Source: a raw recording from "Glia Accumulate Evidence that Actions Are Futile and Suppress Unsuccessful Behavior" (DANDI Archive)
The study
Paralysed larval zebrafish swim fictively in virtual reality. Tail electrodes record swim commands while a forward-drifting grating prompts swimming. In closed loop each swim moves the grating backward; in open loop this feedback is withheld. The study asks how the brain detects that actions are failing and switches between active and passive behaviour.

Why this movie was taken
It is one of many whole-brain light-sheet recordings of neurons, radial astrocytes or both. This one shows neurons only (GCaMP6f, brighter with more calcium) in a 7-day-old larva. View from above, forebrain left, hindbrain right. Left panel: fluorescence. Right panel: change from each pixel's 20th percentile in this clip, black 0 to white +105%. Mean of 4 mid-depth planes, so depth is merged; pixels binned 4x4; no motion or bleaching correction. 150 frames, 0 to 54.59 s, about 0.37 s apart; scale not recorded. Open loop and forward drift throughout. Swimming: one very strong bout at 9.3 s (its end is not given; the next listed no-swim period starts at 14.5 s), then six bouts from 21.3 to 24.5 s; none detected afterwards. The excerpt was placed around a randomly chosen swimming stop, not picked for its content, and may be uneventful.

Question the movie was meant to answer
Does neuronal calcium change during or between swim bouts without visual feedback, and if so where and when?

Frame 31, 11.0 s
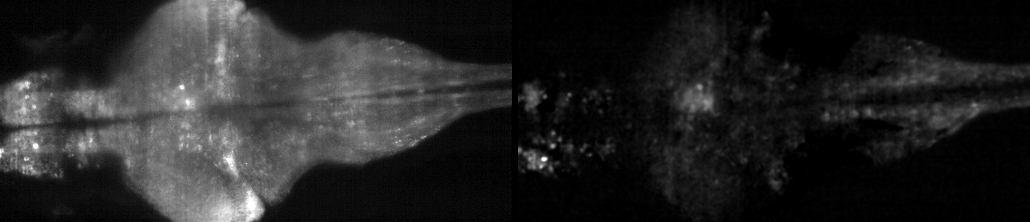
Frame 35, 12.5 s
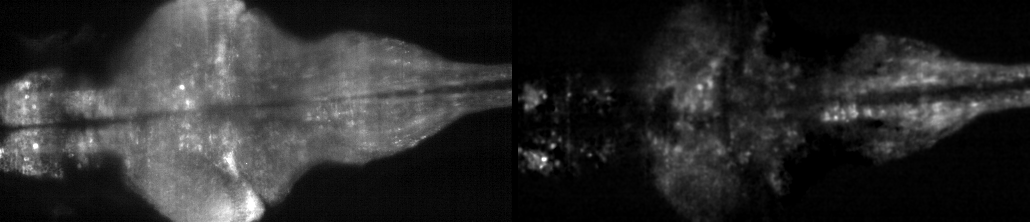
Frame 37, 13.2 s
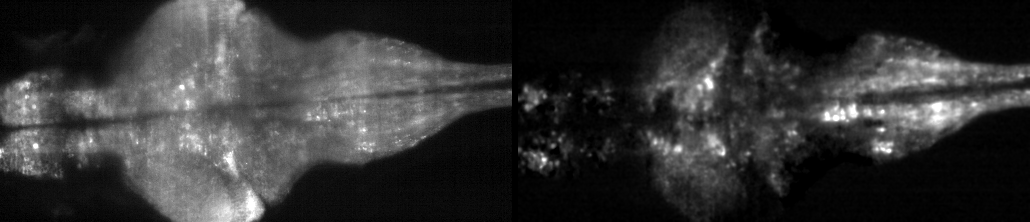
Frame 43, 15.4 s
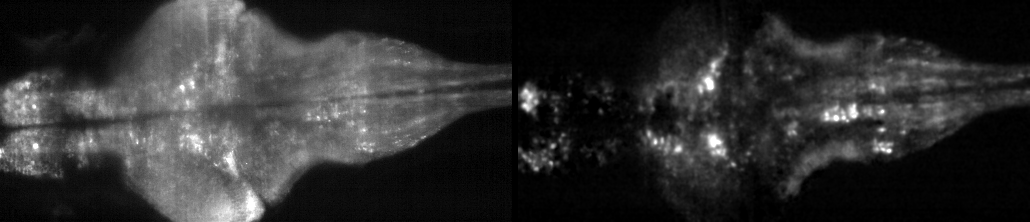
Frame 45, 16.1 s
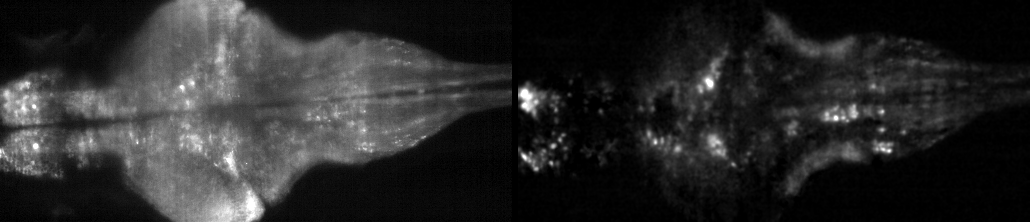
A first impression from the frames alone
Bilateral bands fall with swimming and overshoot within a frame of its end. Seen: both bands drop as the strong bout starts, stay low for over 5 s, then jump above their pre-bout level at 15.0 to 15.4 s as caudal hindbrain signal collapses. Smaller dips and rebounds accompany the later surges (21.6, 22.3, 23.1 to 23.4, 24.2 s). The brain does not shift sideways. Known: lateral medulla neurons can suppress swimming or fall with swim vigour, and lateral-line input is silenced during fictive swimming. Inference: the bands are inhibited by the swim command and rebound on release. This may separate a stop signal from ordinary sensory disinhibition.

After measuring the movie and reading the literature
Paired hindbrain bands dip as motor signals rise
In this fish two matching strips at the sides of the hindbrain dim during one very strong swim attempt and brighten sharply when it ends, a pattern that fits swim-opposing neurons or a swim-silenced water-flow sense already described in print, though which tissue it is was not tested.

Not tested, and not testable on these plane-averaged clips: which tissue the bands are, whether the swim command inhibits them, and whether each plane shows the change.

What is seen: two mirror-image strips along the lateral rostral hindbrain dim at the start of one very strong bout, stay low for over 5 s, and jump by 23 points in one frame as it ends, the largest of 149 frame steps. The later six bouts yield two resolved dip-and-rebound pairs. The onset fall is not remarkable by itself, since an equal fall occurred at 7.7 s with no swim, and the strips were already raised and decaying when the clip began.

The robust part is opposition to motor activity. In 4 of 4 neuronal movies the strips anticorrelate with the caudal motor tracts beyond every circular shift, also in no-swim frames alone. They were low at 28 of 29 small resting motor peaks, which may be undetected weak swims or subthreshold events. The sustained parts are less general: level fell during 3 of 6 swim groups and rose in 3; it was clearly higher after than during swimming in 5 of 8. The closed-loop group showed neither, with only three bouts. The glia-labelled fish shows a similar pattern overall but not beyond chance at rest; the two-colour fish is too dim to judge.

Could the data preparation cause it? Excerpting affects the baseline. Lateral motion was at most about 0.1 pixel between windows. Depth averaging could hide a local focus change: resting dips altered band texture little, but the 15 s jump altered it more than simulated small shifts or blur. Real activity does this too, so I give artefact about 10%.

The interpretation is only partly supported. Inhibition is inferred from anticorrelation. Rebound is doubtful: the peak was alike after 1 s and 5 s of dip, and pixels that fell at onset were not those that overshot (r 0.02). A separate excitation unmasked at the stop fits as well.

The leading account, about 55%, is the lateral medulla population L-MO, reported as anticorrelated with vigour, oscillatory and raised after struggles. Its fast decay during continuing passivity counts against this. Lateral-line corollary discharge, about 30%, is also published. The movie cannot separate them, so the first reader's hoped-for distinction is not delivered. The source paper could not be opened. The finding is real in this fish but ordinary in kind.

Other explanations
About 30%: lateral-line corollary discharge in the medial octavolateralis nucleus or nearby neuropil. For: fictive swimming suppresses afferent output there with recovery near 100 ms (PMC6947483); afferents fire more after swims (PMC8530527); neuropil look; speed. Against: the usual paralytic, alpha-bungarotoxin, can block the hair-cell receptor (though possibly briefly), paralytic not verified for this fish; the seconds-long elevation is long for this.
About 10%: local depth shift or other optical artefact. For: plane averaging, no calcium-insensitive reference, band texture changed at the 15 s offset more than simulated small shifts, and a similar pattern in the glia-labelled movie. Against: no lateral shift, stable neighbours, bilateral symmetry, recurrence in other fish, resting dips confined to the bands with little texture change.
About 5%: other neuropil, such as cerebellar or vestibular. L-MO and lateral-line tissue may also overlap in this projection.

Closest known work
Nearest: PMC12265949 (opened): Fig. 4 caption gives L-MO activity anticorrelated with swim vigour in one fish, mutual inhibition with motor regions, and struggle-evoked L-MO activity over 0-60 s. Same sign and context; figure not seen; a single-frame jump is not mentioned in passages read.
PMC12889612 (opened): L-MO dominates the map of motor-negative cells (Fig. 4F caption), oscillates in phase with swim initiation (S6B-D). Differs: task; no rebound in passages read.
PMC6947483 (opened): fictive swimming suppresses lateral-line afferent output in the medial octavolateralis nucleus (Fig. S3). Differs: afferent terminals.
PMC8530527 (opened): spontaneous afferent spiking peaks after swims. Differs: single-afferent spikes.
PMC11839093 (opened): lateral-line input mapped; no swim effect in passages read.
Left as new, if anything: the speed of the offset jump in the bands, and its poor spatial match to the onset fall, both from one movie.

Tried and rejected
Lateral motion, duplicated frames and saturation: rejected. Display scaling: avoided by using the fluorescence panel. Global brightness: rejected, as neighbours rise during swims or barely change at rest. Depth shift: tested indirectly by texture; disfavoured for resting dips, not excluded for the 15 s jump. Sustained dimming during every swim group: rejected, 3 of 6. Overshoot decay fit: poorly constrained (tau 9.6 s with negative offset after 15 s; 1.75 s after 25.6 s), not used. First registration failed on a library argument.

